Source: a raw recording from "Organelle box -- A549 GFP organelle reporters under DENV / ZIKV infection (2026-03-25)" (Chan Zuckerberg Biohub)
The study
Live human lung adenocarcinoma cells (A549), each well carrying one GFP-tagged marker (NPM1, H2BC21, ACTB, SLC3A2 or G3BP1), were imaged in 3D on a spinning-disk confocal in two uninfected wells, a Dengue-infected well and a Zika-infected well. The collection allows organelle reporters to be compared across these conditions. With G3BP1 there are 9 Zika fields, 9 Dengue fields and 17 uninfected fields; fields of one well may overlap and are not independent replicates.

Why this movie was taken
It is one of the Zika fields, not chosen for what it shows. Left: GFP-tagged G3BP1, a marker for stress granules, as a maximum projection that may not span the whole cell depth (gamma 0.7, fixed contrast, brightest parts can saturate). Right: label-free phase, one plane, reconstructed from brightfield. Scale 0.353 µm per pixel. There are only 4 frames, at 0, 6, 12 and 18 h after the first. Filming began a few hours after virus was added; exact delay and dose are not given. No channel reports which cells are infected. Cells can move, divide or detach unseen between frames. Bleaching, drift and focus are uncorrected.

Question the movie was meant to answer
In a well given Zika virus, do the distribution and brightness of G3BP1, and the cells' shape and number, change over 18 h, and if so in which cells?

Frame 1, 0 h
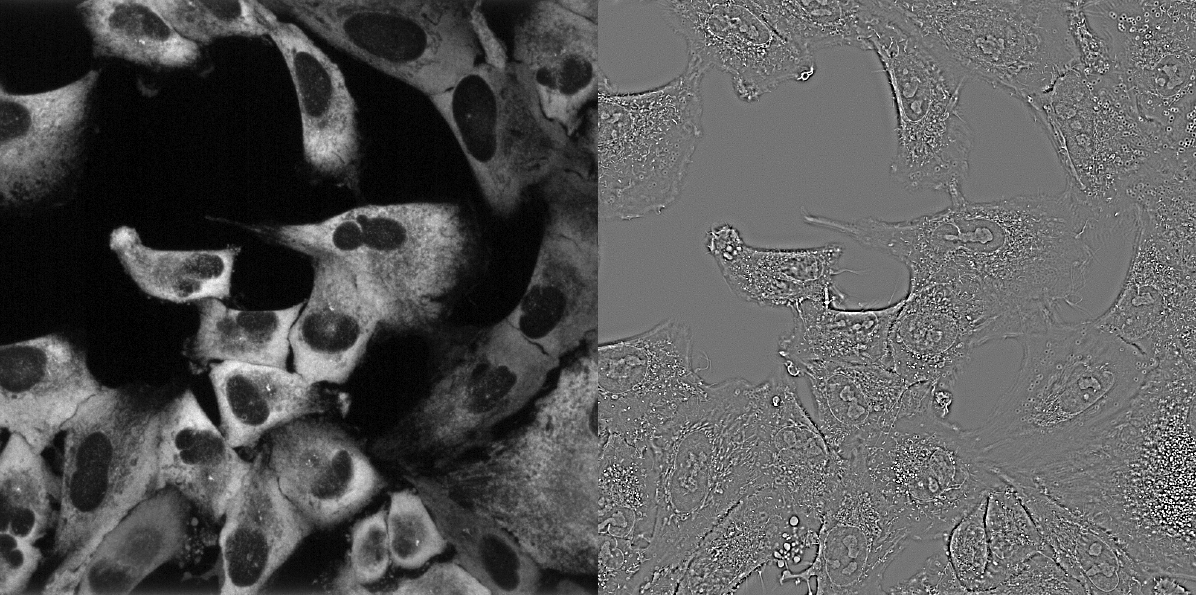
G3BP1 is an RNA-binding protein that normally circulates through the cytosol. When translation stalls, for example after the kinase PKR senses double-stranded viral RNA, untranslated mRNAs are released and G3BP1 condenses with them into stress granules. Zika copies its RNA within remodelled ER membranes, and in other work it often blunts granule assembly and uses G3BP1 to support replication. The experiment therefore asks whether these cells build granules, keep G3BP1 dispersed, or change shape and die.

At this point G3BP1 is mostly dispersed: it fills the cytoplasm and is largely kept out of the nuclei, with no widespread stress granules. A few cells carry one or a few small bright spots near the nucleus, too sparse to call a stress response. Cells differ in brightness, which may reflect thickness as much as expression, since broad, thin cells and edges look dim.

The cells are mostly well spread and attached, with nucleoli visible in phase, and they leave open substrate into which some extend thin processes. Several have lobed or paired nuclei, and one narrow cell ends in a rounded, vesicle-filled tip, perhaps a retracting tail. Infection could already be under way, but nothing here identifies infected cells, so this is an early reference rather than an uninfected baseline.

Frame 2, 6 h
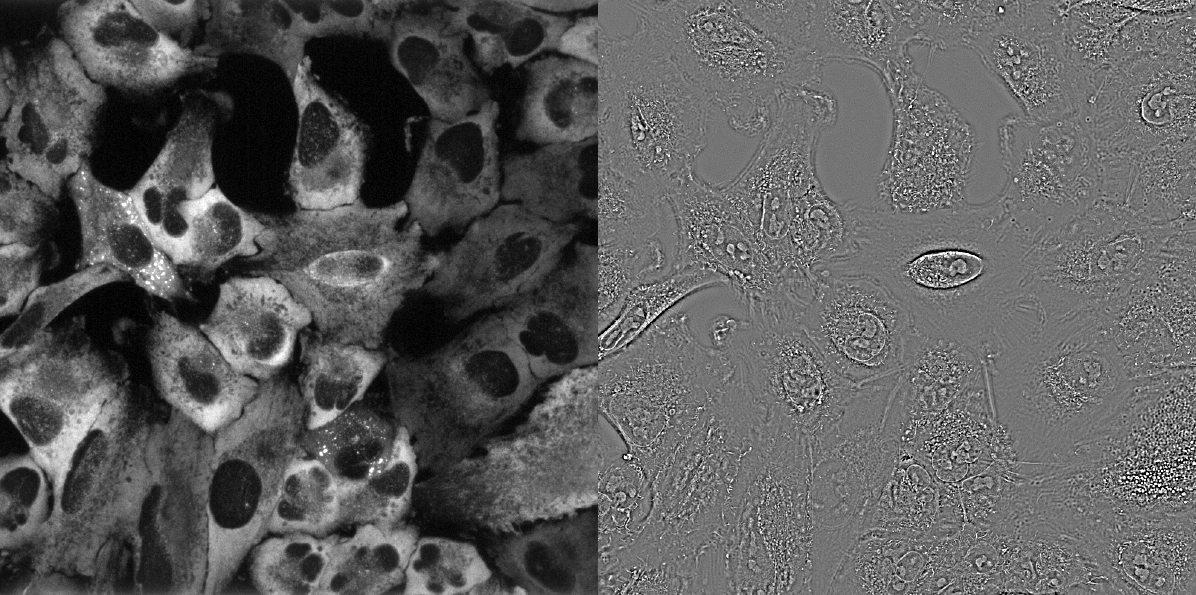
Two cells now hold many bright G3BP1 granules, one beside the remaining gap and one in the crowded group below it, while their immediate neighbours keep the protein dispersed. The scattered granules differ from the few perinuclear specks seen earlier, which uninfected fields show too. They could be stress granules, but G3BP1 alone cannot prove it: given double-stranded RNA, A549 cells mostly activate RNase L and form smaller, rounder G3BP1 bodies instead (PMC7008361). Between granules the cytoplasm is dimmer than in several neighbours, perhaps because G3BP1 has been drawn into them, though thinness or lower expression could also explain it.

Such cell-by-cell onset would fit PKR or RNase L sensing viral RNA in individual infected cells. Three uninfected fields show no such cells at this time, but other stresses could act here, and granule-free cells may be uninfected or infected with assembly blocked. Both granular cells remain attached and spread, so this is not visibly a death response.

Meanwhile the cells have covered about half of the open substrate, by moving, spreading and possibly dividing. One compact oval body with a sharp phase edge sits within a thin cell sheet; it may be a contracting cell or one perched on top.

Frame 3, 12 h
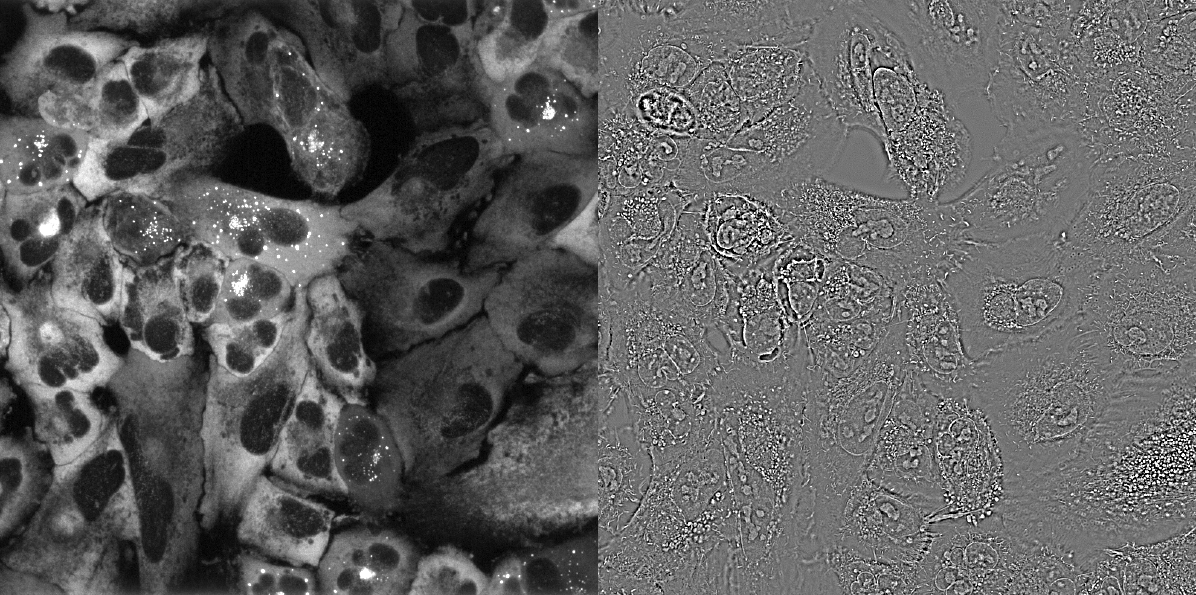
Granule-bearing cells have increased from two to roughly ten, scattered through the field among neighbours that still keep G3BP1 dispersed. In most of them, round granules, typically about 1 µm across, are strewn through a smooth cytoplasm and crowd beside the nucleus; the granular cell in the lower group may be the one seen at 6 h, but six-hour gaps prevent secure tracking. More cells crossing the threshold at different times fits unsynchronised infection. In other A549 work PKR-dependent eIF2α phosphorylation also comes late, after 12 h of Zika infection (PMC10653888), although small round bodies fit RNase L activity as well. Uninfected fields at this time lack such cells, which argues against imaging or crowding as the cause.

A second pattern has appeared: one cell near the left edge concentrates G3BP1 in a single bright mass cradled by its nuclear lobes, and a few others show fainter patches beside indented nuclei. Zika gathers ER into large perinuclear replication compartments (PMC10754076), so G3BP1 may be collecting there. The nuclear lobes themselves are no sign of infection, since they were present from the start and are common in uninfected cells.

Most granular cells remain attached, while a few cells look compact with sharp phase edges. The open gap has shrunk further.

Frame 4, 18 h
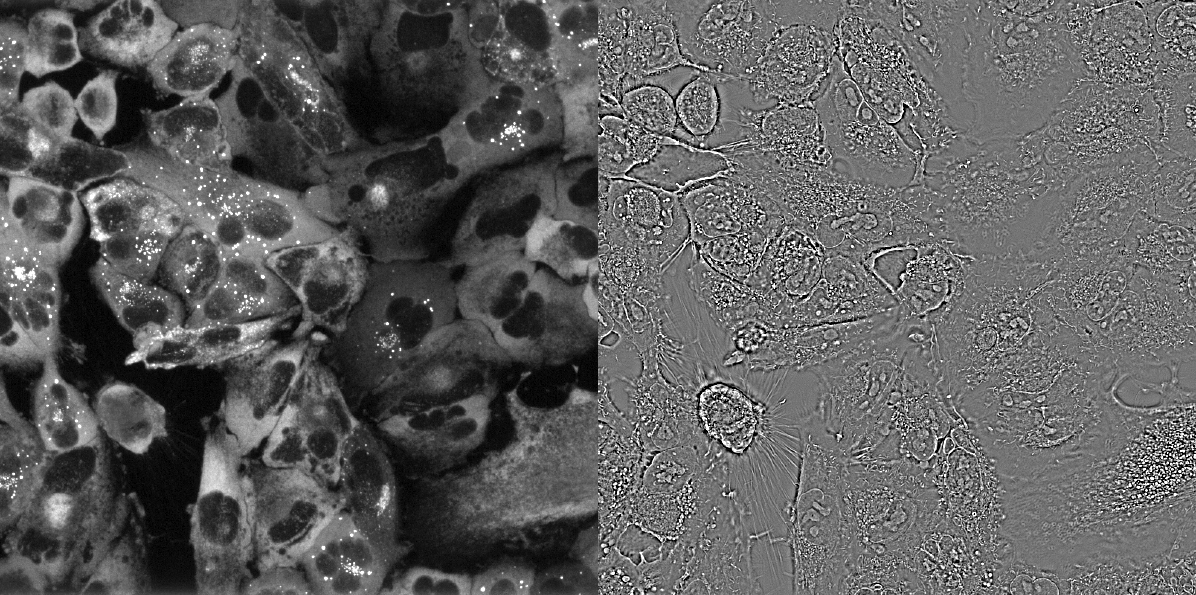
More cells have entered the granular state, now about twenty, while most of the field's other cells still keep G3BP1 dispersed. The large central cell, recognisable by its paired nuclei, carries granules at both 12 and 18 h and stays spread, so its response is probably sustained, although granules could have dissolved and re-formed between frames. The perinuclear masses also change. Near the left edge, what is probably the same cell still rings a patch with its nuclear lobes, but G3BP1 there has faded to little above the cytoplasm. In at least two other cells, faint patches have become compact bright masses beside the nucleus, so this accumulation seems to build and decline on each cell's own schedule.

The sheet is now losing cohesion. The upper gap is mostly covered, by thin cell margins, but a new one has opened where a thin cell lay at 12 h, and two small compact cells beyond it stand isolated in another space. A rounded cell trails retraction fibres across the new gap, so it has probably pulled in from that ground. It lacks granules and a clear nuclear void, and could be dying or in mitosis; uninfected fields also contain rounded mitotic cells. Beside the gap, a narrow, bright, grainy cell looks contracted, with bleb-like swellings at its tip, suggesting injury. Virus-induced damage is plausible, but contraction does not track simply with granules.

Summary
G3BP1 normally patrols the cytosol and condenses with stalled mRNAs when translation is blocked, as when PKR senses viral RNA. At 0 h it was dispersed in nearly all cells, with only a few perinuclear spots. By 6 h two cells had scattered granules. About ten had them by 12 h and about twenty by 18 h, always beside neighbours that kept G3BP1 dispersed. Three fields from the two uninfected wells gained no granular cells over the same 18 h, whereas two other fields of the Zika well did. This staggered, cell-by-cell recruitment would fit unsynchronised infection, with each cell crossing a threshold separately. The granules may be stress granules, or the smaller, rounder bodies that A549 cells form when RNase L is active (PMC7008361). The large central cell with paired nuclei carried granules at both 12 and 18 h while staying spread, so granules can probably persist without prompt death. From 12 h some cells instead gathered G3BP1 in compact patches beside indented nuclei; by 18 h one such mass had faded while others had brightened. The cells closed most of the early gaps by 12 h, but by 18 h the sheet had opened elsewhere, beside a contracted, blebbing cell and a rounded cell on retraction fibres.

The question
Partly. G3BP1 distribution clearly changes in a growing subset of cells, from mostly dispersed at 0 h to granular at 6, 12 and 18 h. Its brightness shows no uniform shift: the typical cell level drifts down by less than a tenth, as in uninfected fields, while granules and perinuclear masses become locally bright. Cell shape changes mainly at 18 h, when a few cells contract or round up, some without granules. Open area fell from roughly a third of the field to under a tenth, then rose again; the three uninfected fields kept filling, and the two other Zika fields did not reopen, so this retreat may be local. Cell number in the field roughly doubles by eye, but movement, division and loss were not followed. The comparison links granules to the Zika well, not to imaging itself; it cannot say whether individual granular cells are infected, and one well is not a replicate.

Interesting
First, granular cells are bunched in the central-left group at 18 h, while the large cell at the lower right stays granule-free throughout. Local viral spread or shared descent could explain this; confidence is low in one field. Map granules against viral envelope or dsRNA staining across wells, with frequent imaging.

Second, the compact perinuclear patches differ from the scattered granules. Similar masses appear in the other Zika fields but not in the uninfected ones examined. They may be G3BP1 at replication sites, where it was found in Huh7 cells (PMC6613768), but another A549 study saw no enrichment there (PMC10830107). Thick cytoplasm beside a nucleus remains possible. I am confident the pattern exists, but not of its cause. Co-stain dsRNA, NS3, TIA1 and poly(A) RNA, test RNase L-deficient and PKR-deficient cells, and use arsenite as a granule control.

Third, lobed or multiple nuclei are common, and granules often crowd between the lobes. Uninfected fields are full of such nuclei too, so this is largely a trait of the cell line, perhaps from failed division or fusion. Whether a perinuclear cluster deepens the indentation in infected cells is open. Score nuclear shape across wells with a nuclear marker.

